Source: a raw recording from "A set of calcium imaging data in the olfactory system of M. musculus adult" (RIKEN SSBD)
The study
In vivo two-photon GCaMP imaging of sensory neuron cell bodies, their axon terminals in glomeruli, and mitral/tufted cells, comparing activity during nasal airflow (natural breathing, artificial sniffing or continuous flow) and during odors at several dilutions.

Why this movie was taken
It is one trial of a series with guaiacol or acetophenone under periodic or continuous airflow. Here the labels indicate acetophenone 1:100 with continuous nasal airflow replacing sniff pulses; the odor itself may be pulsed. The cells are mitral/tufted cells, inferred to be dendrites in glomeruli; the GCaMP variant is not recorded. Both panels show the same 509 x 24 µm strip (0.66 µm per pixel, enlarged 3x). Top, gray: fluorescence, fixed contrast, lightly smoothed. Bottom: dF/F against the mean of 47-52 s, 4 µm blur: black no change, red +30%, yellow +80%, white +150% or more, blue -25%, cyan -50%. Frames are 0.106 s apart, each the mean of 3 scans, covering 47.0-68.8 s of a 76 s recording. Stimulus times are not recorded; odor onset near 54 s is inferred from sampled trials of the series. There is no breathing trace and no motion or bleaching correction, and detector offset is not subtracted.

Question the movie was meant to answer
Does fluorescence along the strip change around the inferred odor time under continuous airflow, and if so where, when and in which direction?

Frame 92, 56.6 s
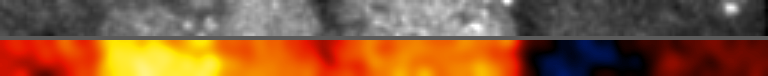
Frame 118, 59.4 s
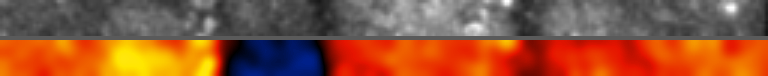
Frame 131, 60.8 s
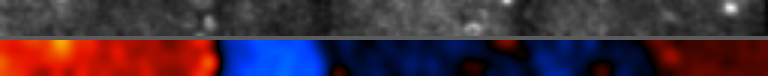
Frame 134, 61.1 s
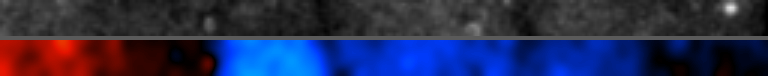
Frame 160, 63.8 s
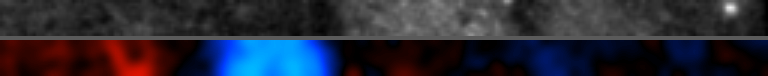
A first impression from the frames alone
A tuft driven strongly by the stimulus weakens burst by burst, then loses ongoing calcium for at least 8 s. Seen: peaks fall from about 80% (third burst) to under 30%. Troughs sink below baseline while bursts continue. The tuft then sits about 40% below its pre-odor level, as dim as the poorly labelled tissue around it, and only starts to recover after about 66.9 s. The adjacent middle tuft keeps 85-95% peaks and is back at baseline by 61.5 s. Inference: one glomerulus combines excitation with loss of a high tonic calcium level. Because the falling trough and falling peak develop together, both could come from one process, such as adapting sensory neurons that also carry the tonic (perhaps airflow-driven) drive, or presynaptic GABA-B restraint. The general phenomenon of odor adaptation is known; the less expected part is selective loss of resting activity that outlasts the stimulus by more than its duration.

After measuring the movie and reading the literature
One glomerulus goes quiet after a strong odor
In one mouse, one of six glomerular regions answered a strong odor less and less from pulse to pulse and then stayed below its resting brightness for at least 8 s in both steady-airflow trials, but became active again within about 2 s in both trials with sniff-like air pulses; the cause was not tested.

What this record cannot settle comes first. It has no no-odor trial, axon-terminal imaging, drugs, airflow-off period, or flow or odor trace. The cause of the dimming is therefore untested. Everything comes from one field in one mouse.

What is seen is firm. One glomerular tuft, bright at rest under steady airflow, answers acetophenone with bursts that weaken from about +78% to +28%, with troughs sinking below baseline while bursts continue. It then sits 36-39% below its earlier level, or 72-74% when measured above the display black level. All eight sub-areas of the tuft fall. Only this one of six large regions shows such a loss in the two continuous-flow trials, 2 of 2. It begins to rise near 67 s but is not half recovered by 68.8 s. Registration excludes drift. Averaging three scans blurs single peaks but cannot make an eight-second plateau in one tuft.

Guaiacol leaves no lasting loss in this tuft, 0 of 2, although it drives the neighbouring tuft about as strongly. That neighbour alone is therefore not enough to cause it. The doses differ, so odor identity and strength are not separated.

Under periodic airflow the tuft follows clean-air sniffs before odor. Acetophenone first excites it, then its rhythm shrinks from about 0.22 to 0.04 just after odor. It is half back by 62.1-62.4 s, overshoots, and its mean falls again to 37-41% below baseline after 67.5 s, in 2 of 2 trials. Eight seconds is thus not a fixed recovery time. But another tuft gains a new sniff rhythm after odor in both trials, which suggests residual odor, so the quick return may not be a pure clean-air response. Other regions also have smaller after-effects.

The likeliest cause is adaptation of this glomerulus's own excitatory drive, about 55%, with inhibition inside the glomerulus or cell hyperpolarisation next. Whether one process lowers both peaks and resting level remains open. I compared a shared-gain and a subtractive model. Neither won: subtractive was slightly better in one trial and gain in the other, though gain left the post-odor level too high in both. The first reader's single-process idea is possible but not shown, and no test here points to GABA-B.

The nearest paper that I opened is PMC8059884, with adapting and suppressive mitral/tufted responses often matched by falling glutamate. What remains new, in the passages I read, is a loss outlasting the odor by at least 8 s that depends on airflow pattern, in one glomerulus. The probable source, Iwata et al. 2017, could not be read and may plot these trials in Fig. 8 or S8.

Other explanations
1. Inhibition within the glomerulus (GABA-B, dopamine) or hyperpolarisation of the mitral/tufted cells (about 25%). Fits the private, below-baseline loss. Against: over 8 s is long, and periodic trials recover in about 2 s. Not excluded.
2. Lingering acetophenone, or receptor antagonism by it (about 12%). For: A stays raised after odor in 2 of 2 continuous trials (+49/+44%) and gains a new sniff rhythm in 2 of 2 periodic trials (0.022-0.023 before, 0.092-0.096 after), so residual odor may be present. This also means that B's 'recovery' in periodic trials could be partly a response to residual odor. Against: the same odor strongly excites B. A's change could instead be a circuit after-effect.
3. Lateral inhibition from other tufts (about 5%). C alone is insufficient: guaiacol drives C with peaks of 0.65-0.74, yet B ends within -0 to +5% of baseline (2 of 2). Tufts driven only by acetophenone (D, F) are not excluded. Guaiacol was 1:1000 and acetophenone 1:100, so dose is not matched.
4. Flow or delivery change at odor offset (about 2%). Several tufts dip briefly at 60.8-61.3 s; B alone stays low.
5. Focus, drift or bleaching (under 1%): excluded by registration, confinement to B, repetition, odor dependence and return of baseline in later trials.

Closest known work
Nearest: PMC8059884 (opened, passages; Moran et al. 2021). Same: adapting and suppressive mitral/tufted responses, with calcium suppression usually matched by glutamate below baseline, and sensory adaptation offered as one cause. Left as new: in one glomerulus, a loss that outlasts the odor by at least 8 s under continuous flow (2 of 2) but not under periodic flow (0 of 2). I did not see this in the passages read.
PMC4585128 (opened, passages): habituation after 30 s odor, recovering over minutes, attributed to sensory neurons; tests later odor responses, not the resting signal.
PMC13116878 (opened, passages): basal glomerular calcium partly driven by airflow and sensory neurons; no fast post-odor loss in the passages read.
PMC8578712 (opened, passages): blocking ionotropic glutamate receptors reduces adaptation in some glomeruli, so bulb circuits can contribute.
PMC3027679 (opened, passages): clean airflow drives mitral/tufted firing; continuous flow gives continuous firing.
PMC3166066 (opened, passages): most spontaneous bulb activity survives nerve block, evidence against assuming a sensory source.
PMC4672005 (opened, passages): adaptation within an odor resembles a 3- to 10-fold lower concentration.
Not opened: PMC7335155 (search result only); PMC3761593 (not in the collection).

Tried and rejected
Rejected: focus or drift, bleaching, saturation, duplicate frames; lateral inhibition from C alone (guaiacol trials).
Not decided: shared gain against subtractive shift.
Processing: each frame averages 3 scans (0.106 s), about six samples per 0.6 s burst, so single peaks are uncertain and may be understated. C, in the same frames, shows no comparable decline, and a plateau of 8 s cannot come from averaging. Raw dF/F understates the loss because offset is included; the black-level figure may overstate it if black clips true signal. The clip ends at 68.8 of 76 s, so full recovery is unseen. One thin optical section was imaged.
Measurements against a clean, selective story: D falls 19-22% after odor in both periodic trials and E 18-19%, the latter against 11% baseline scatter; A gains a sniff rhythm there; after guaiacol E is raised 50-64% at 63.5-66.5 s, and C ends 21-24% below baseline after 67.5 s, in both trials. So other tufts also have after-effects, and B's is the largest loss rather than the only change. The flattening of B's small fluctuations may partly be lower shot noise.

